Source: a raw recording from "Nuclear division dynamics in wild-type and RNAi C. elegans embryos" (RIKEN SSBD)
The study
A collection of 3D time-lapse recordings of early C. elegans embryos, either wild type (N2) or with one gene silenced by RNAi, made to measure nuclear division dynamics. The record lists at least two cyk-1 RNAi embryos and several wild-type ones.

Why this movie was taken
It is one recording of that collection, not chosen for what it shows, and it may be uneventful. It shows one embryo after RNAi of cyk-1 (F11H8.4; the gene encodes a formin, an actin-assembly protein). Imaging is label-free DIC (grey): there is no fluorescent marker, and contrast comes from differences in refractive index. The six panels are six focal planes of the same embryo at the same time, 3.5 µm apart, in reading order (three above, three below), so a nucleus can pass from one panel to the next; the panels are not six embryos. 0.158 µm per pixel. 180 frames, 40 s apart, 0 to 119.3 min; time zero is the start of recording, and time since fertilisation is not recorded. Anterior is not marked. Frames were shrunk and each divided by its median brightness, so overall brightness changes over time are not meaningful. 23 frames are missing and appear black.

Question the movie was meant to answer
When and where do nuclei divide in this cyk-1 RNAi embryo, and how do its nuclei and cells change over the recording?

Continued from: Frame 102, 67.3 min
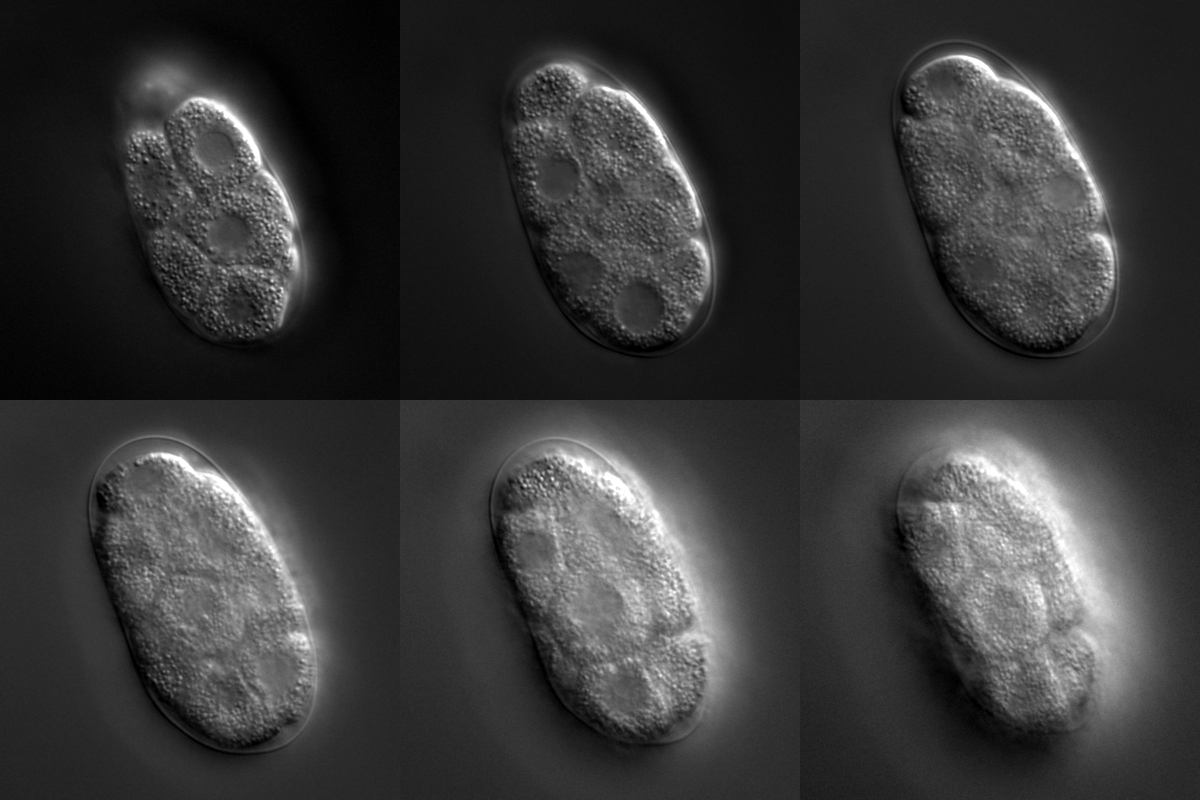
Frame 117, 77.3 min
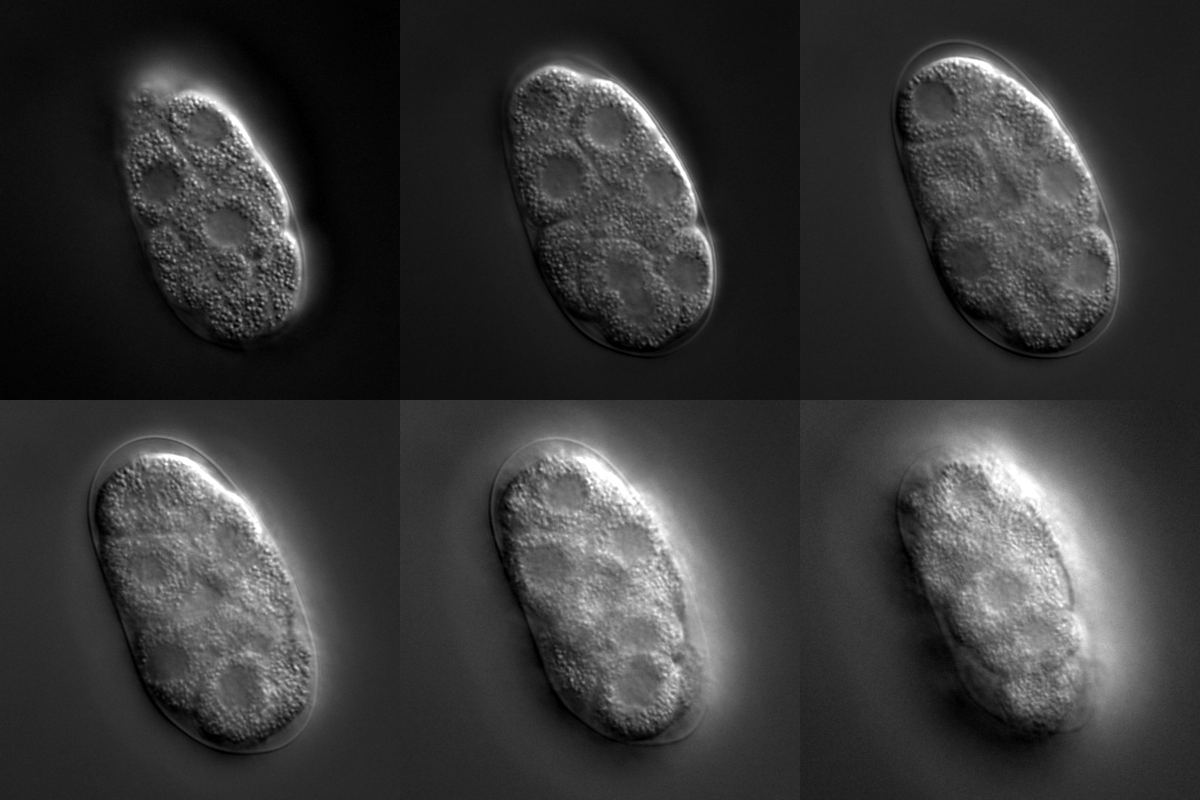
MS and probably E complete their divisions, bringing the embryo to about 14 nuclei, while C now enters mitosis. The broad, blurred clearings in the deep middle lose their outlines by about 69 min, E's within a minute of MS's. Smaller round nuclei begin to reappear there by 72–73 min, and by 76.0–77.3 min several occupy that region, including two deep central ones that are probably E daughters. The mitoses therefore fall at about 67–72 min, although crowding makes individual MS and E identities tentative. Membranes between these new nuclei are not resolved, so their cytokinesis is uncertain.

C's nucleus swells to a large disc by 76.0 min, as it leaves the shallowest plane, then becomes irregular with granules encroaching at 77.3 min, consistent with envelope breakdown. P3 stays round, so the wild-type order of MS and E, then C, then P3 appears preserved.

The AB descendants keep round interphase nuclei and spread against one another. The anterior notches shallow, probably as cortical tension falls and adhesion widens contacts, again with no visible furrow regression.

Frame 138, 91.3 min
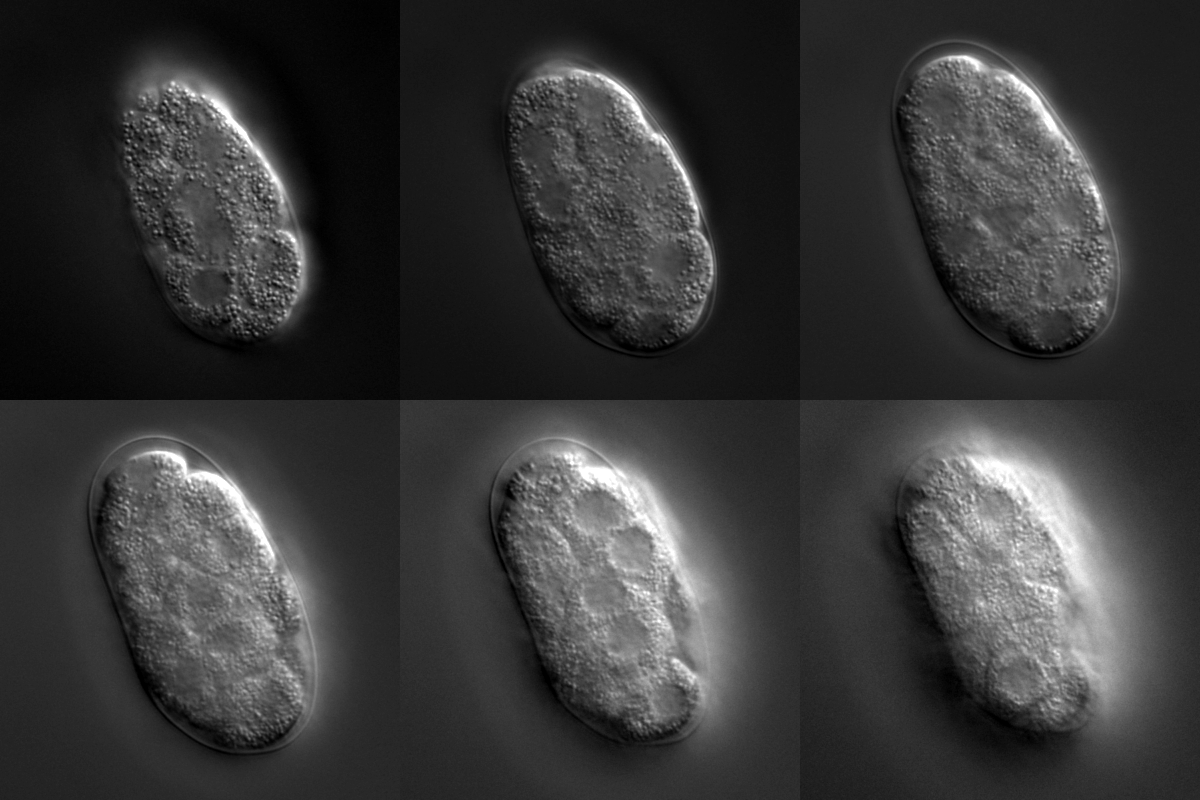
The eight AB cells start another near-synchronous mitosis, after C has divided. By 80.0–82.0 min C's irregular clearing gives way to separate nuclei, and a membrane outlines a small posterior daughter, so its cytokinesis appears successful. P3's large deep nucleus becomes angular at 82.0 min and diffuse by 84.0 min; small posterior nuclei at different depths later suggest D and P4, making about 16 nuclei, though crowding leaves this division tentative.

AB nuclei remain large and round through 89.3 min, when anterior clefts are already deepening, probably from rising cortical tension. By 91.3 min most have dissolved into diffuse clearings, while one shallow cell has a long granule-free zone, consistent with spindle assembly or early anaphase. A row of deep round nuclei, probably MS and E descendants, remains in interphase, preserving the usual order.

The deepest central plane has lost distinct nuclei while the row persists just above. This could be inward movement preceding gastrulation, but embryo roll is equally possible and ingression cannot be called.

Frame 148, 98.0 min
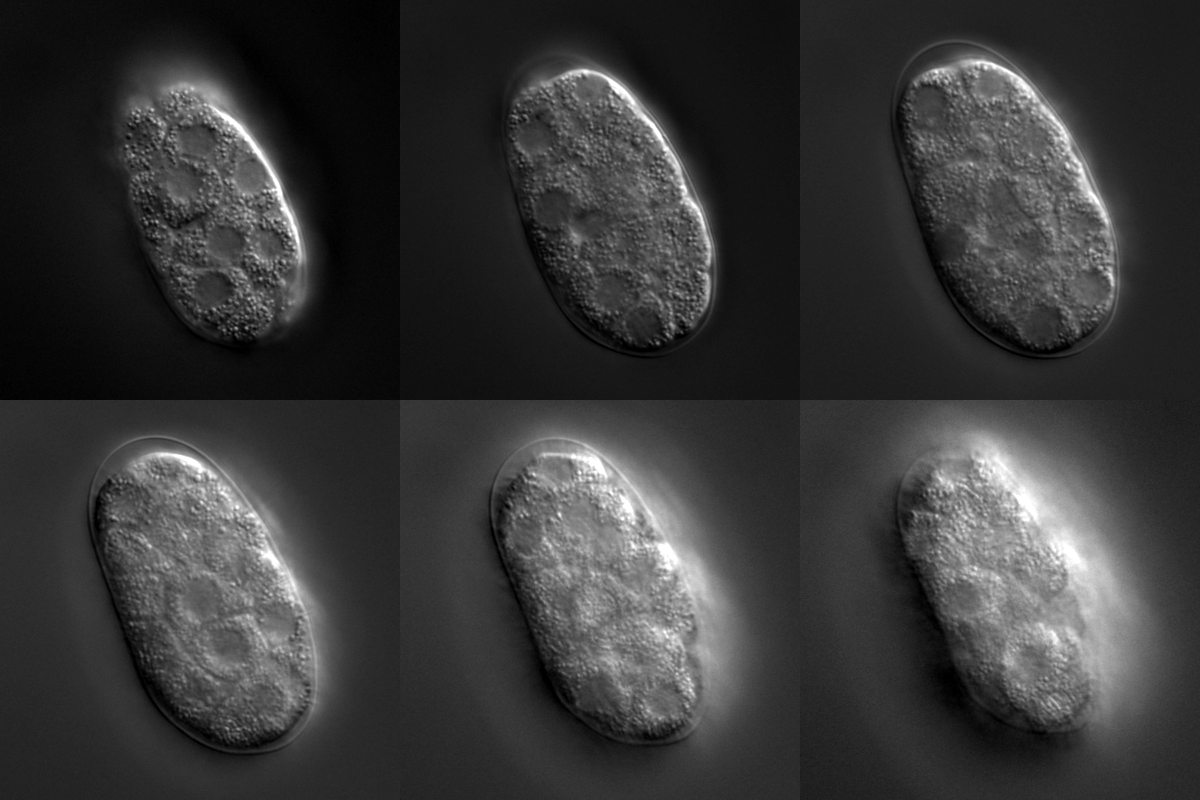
The AB lineage completes its fourth round since the AB founder formed, going from eight to about 16 cells. Paired clearings replace the diffuse ones by 92.6–93.3 min, sharpen into discs by 94.6 min and enlarge through 98.0 min. A membrane isolates the anterior cap cell from 92.6 min, and the anterior notches later shallow. At least some cytokineses therefore succeed, and I see no clear binucleate cell.

The two anterior nuclei of the deep row, probably MS daughters, are sharp at 93.3 min but blur away by 96.0 min, suggesting mitosis just after AB; no daughter nuclei are distinct yet.

The two central nuclei, probably Ea and Ep, stay in interphase and become clearest one plane further inward, while another nucleus, perhaps from AB, appears in the deepest plane near them from 94.6 min. In wild type, Ea and Ep ingress around the 26-cell stage through apical myosin contraction, so gastrulation is now more plausible. A shallow posterior nucleus keeps its depth, arguing against a large roll, although nuclear movement alone could explain the shift.

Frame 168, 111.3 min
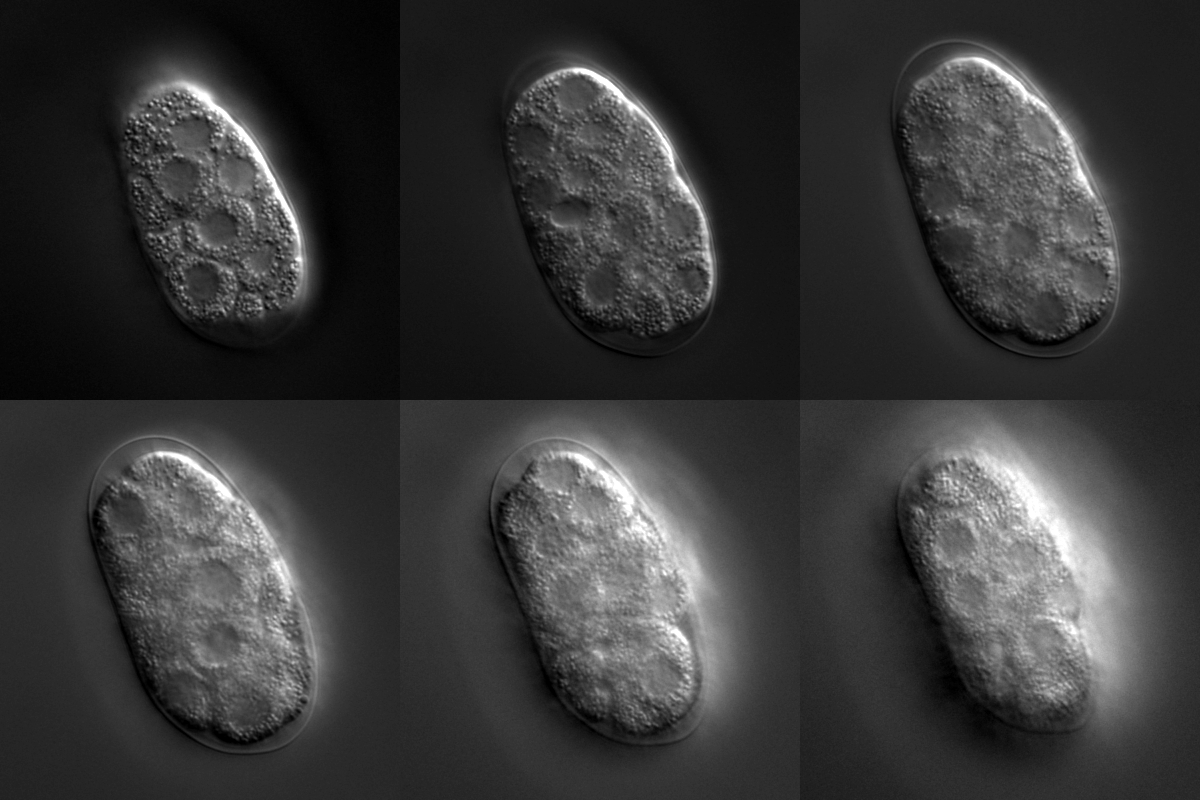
Most of the embryo stays in interphase, with the two probable E daughters pausing deep in the interior as other cells come to lie outside them. Ea and Ep keep round nuclei near mid-depth through 111.3 min, over half an hour after their birth. This fits the lengthened E-lineage cycle that in wild type lets both ingress before dividing again. From 106.6 to 111.3 min several nuclei occupy the deepest plane beside and beneath them, some probably MS granddaughters from the mitoses noted earlier. Gastrulation is thus better supported, though apical constriction is unresolved and neighbouring cells may simply have slid beneath them.

A rounded posterior cell, probably P4 or D, becomes sharply outlined one plane above the deepest from 106.6 min, so its nucleus fades from the deepest plane by shifting rather than clearly dividing. Shallow posterior cells draw back from the eggshell.

Most visible AB nuclei remain large and round, consistent with a slowing cycle; one shallow nucleus narrows at 111.3 min, possibly early mitosis. No furrow visibly regresses.

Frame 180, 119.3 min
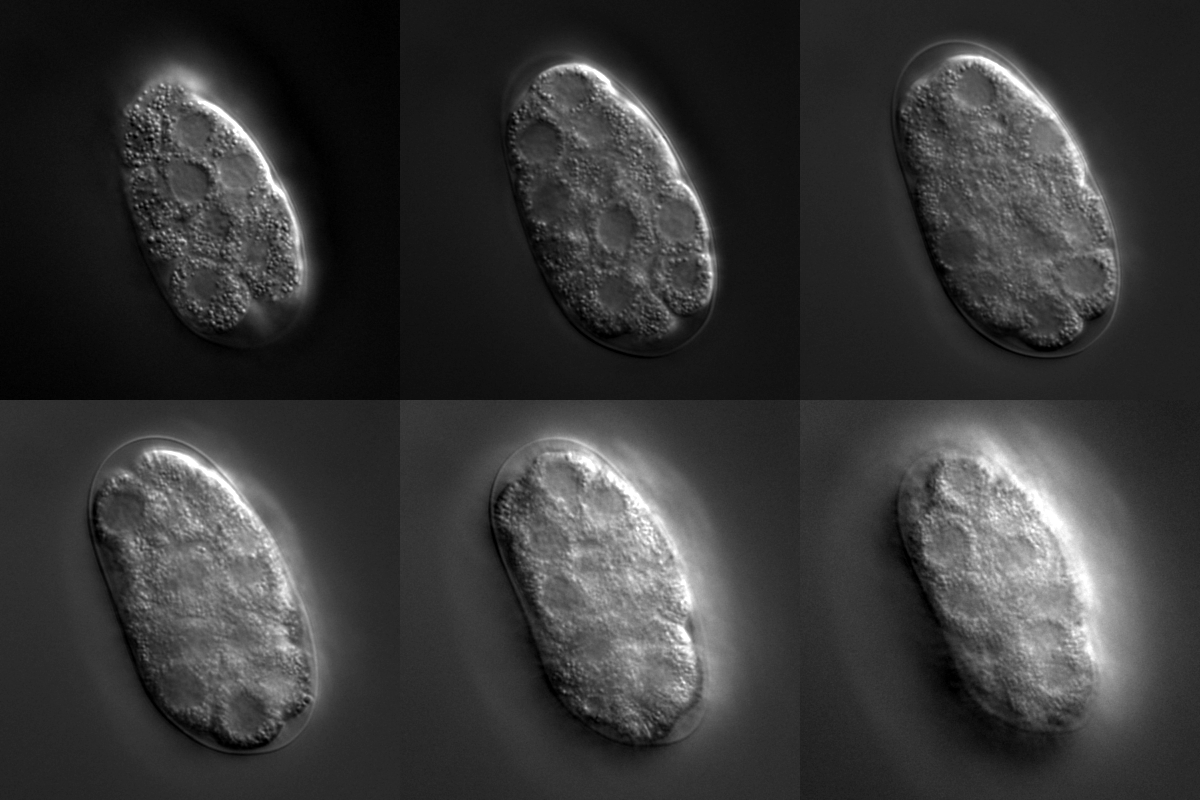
Two deep central nuclei, earlier called Ea and Ep, probably enter mitosis while many surface AB cells stay in interphase. Both are still round in the middle planes at 114.0 min, but their outlines fade through 115.3–118.0 min, and no matching discs appear in adjacent planes. By 118.0–119.3 min only diffuse clearings and a transverse texture remain, as a left–right spindle would give. This comes about 47 min after E's own nucleus broke down and 19 min after the MS daughters blurred. In wild type the Ea/Ep cycle lasts about 42 min and follows the MS daughters by about 19 min (PMC4152275), so the E lineage is roughly on schedule. Because the next AB round usually comes first, AB is more likely late than E early, though the identities are still inferred. Daughter nuclei are not resolved.

The large, rounded posterior cell also loses its nuclear outline by 116.6–118.0 min, consistent with mitosis. It is too tentatively identified to place in the lineage. Its neighbour's nucleus stays sharp, and clefts deepen between the posterior cells, probably because cortical tension rises.

One shallow mid-embryo nucleus sinks by about a plane after a small pit opens beside it, suggesting inward movement; ingression is unproven. AB nuclei remain large and round. The recording ends with no visible furrow regression, consistent with partial CYK-1 loss.

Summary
A C. elegans zygote is divided by spindles that polarity places off-centre and actomyosin rings that cut between the separated nuclei; CYK-1 helps assemble ring actin. Here three pronuclei, not two, met by about 1.3 min and centred by 4.7 min, so the embryo probably kept an extra maternal chromosome set. The zygote made a larger AB and a smaller P1 by 13.3 min. AB divided about two minutes before P1, giving four cells by 28.7 min. ABa and ABp divided at about 44–47 min, EMS at 47–49 min and P2 at 48–51 min, making eight nuclei. AB cells divided again at 61–67 min, followed by MS and probably E at about 67–72 min, C by 82 min and probably P3 after 84 min. Eight AB cells became about sixteen at 91–95 min. Probable E daughters then lay deep while other cells covered them, suggesting gastrulation, and probably entered mitosis at 115–118 min. Cells repeatedly rounded in mitosis and spread together in interphase, probably through changing cortical tension and adhesion.

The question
The movie answers this partly. Up to about 12 nuclei, when and where nuclei divide is fairly clear: zygote (6.0–13.3 min), AB and P1 (22.7–28.7), the AB pair, EMS and P2 (40.7–50.7), and four AB cells (60.6–67.3). Nuclei swell in interphase, lose their outlines and return as pairs, in a largely wild-type lineage order. Boundaries persist (35.3, 48.7 and 58.0 min), with no visible furrow regression or clear binucleate cell. ABp is one of the four-cell blastomeres most sensitive to reduced CYK-1 (PMC6054530), and it cleaved, so CYK-1 loss was probably partial during mitotic divisions, even if polar-body extrusion had failed earlier. Later MS, E, C and P3 identities are less certain because of crowding and unlabelled chromosomes. Membranes parallel to the focal planes also leave some cytokineses unconfirmed. Wild-type recordings allow rough timing comparisons, but one RNAi embryo cannot isolate the RNAi's effect.

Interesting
1. Two touching round nuclei travel together to the paternal pronucleus, and all three stay distinct until about 6 min before one bipolar first division. No polar body is visible beneath the anterior eggshell. Failed polar-body extrusion, as after severe actin depletion (PMC2323969), would explain this and predicts polyploid cells. Confidence is high for three nuclei and moderate for the cause; the second cyk-1 embryo shows only two pronuclei. Film meiosis with histone and membrane markers, then count chromosomes.

2. From the zygote onward, successive AB-line divisions came about 16, 20, 18 and 29 min apart, against roughly 13, 14, 13 and 17 min in one wild-type recording; a second also took about 18 min for the last step. AB had not divided again by 119.3 min. Probable Ea and Ep entered mitosis about 47 min after E, near the wild-type 42 min (PMC4152275), so AB appears late rather than E early. Altered ploidy, temperature or imaging stress could contribute. The slow AB cycle is fairly secure; the reversal depends on tentative identities. Trace lineages with histone and E-specific reporters in control, RNAi and deliberately polyploid embryos at one temperature.

3. Small anterior protrusions appear around AB mitosis (44.7–48.7 min), retract by about 52 min and reappear from 56.7 min. They may be blebs from a cortex weakened by reduced CYK-1. Confidence is moderate for blebs and low for the cause. Image membrane, F-actin and myosin across graded CYK-1 depletion.

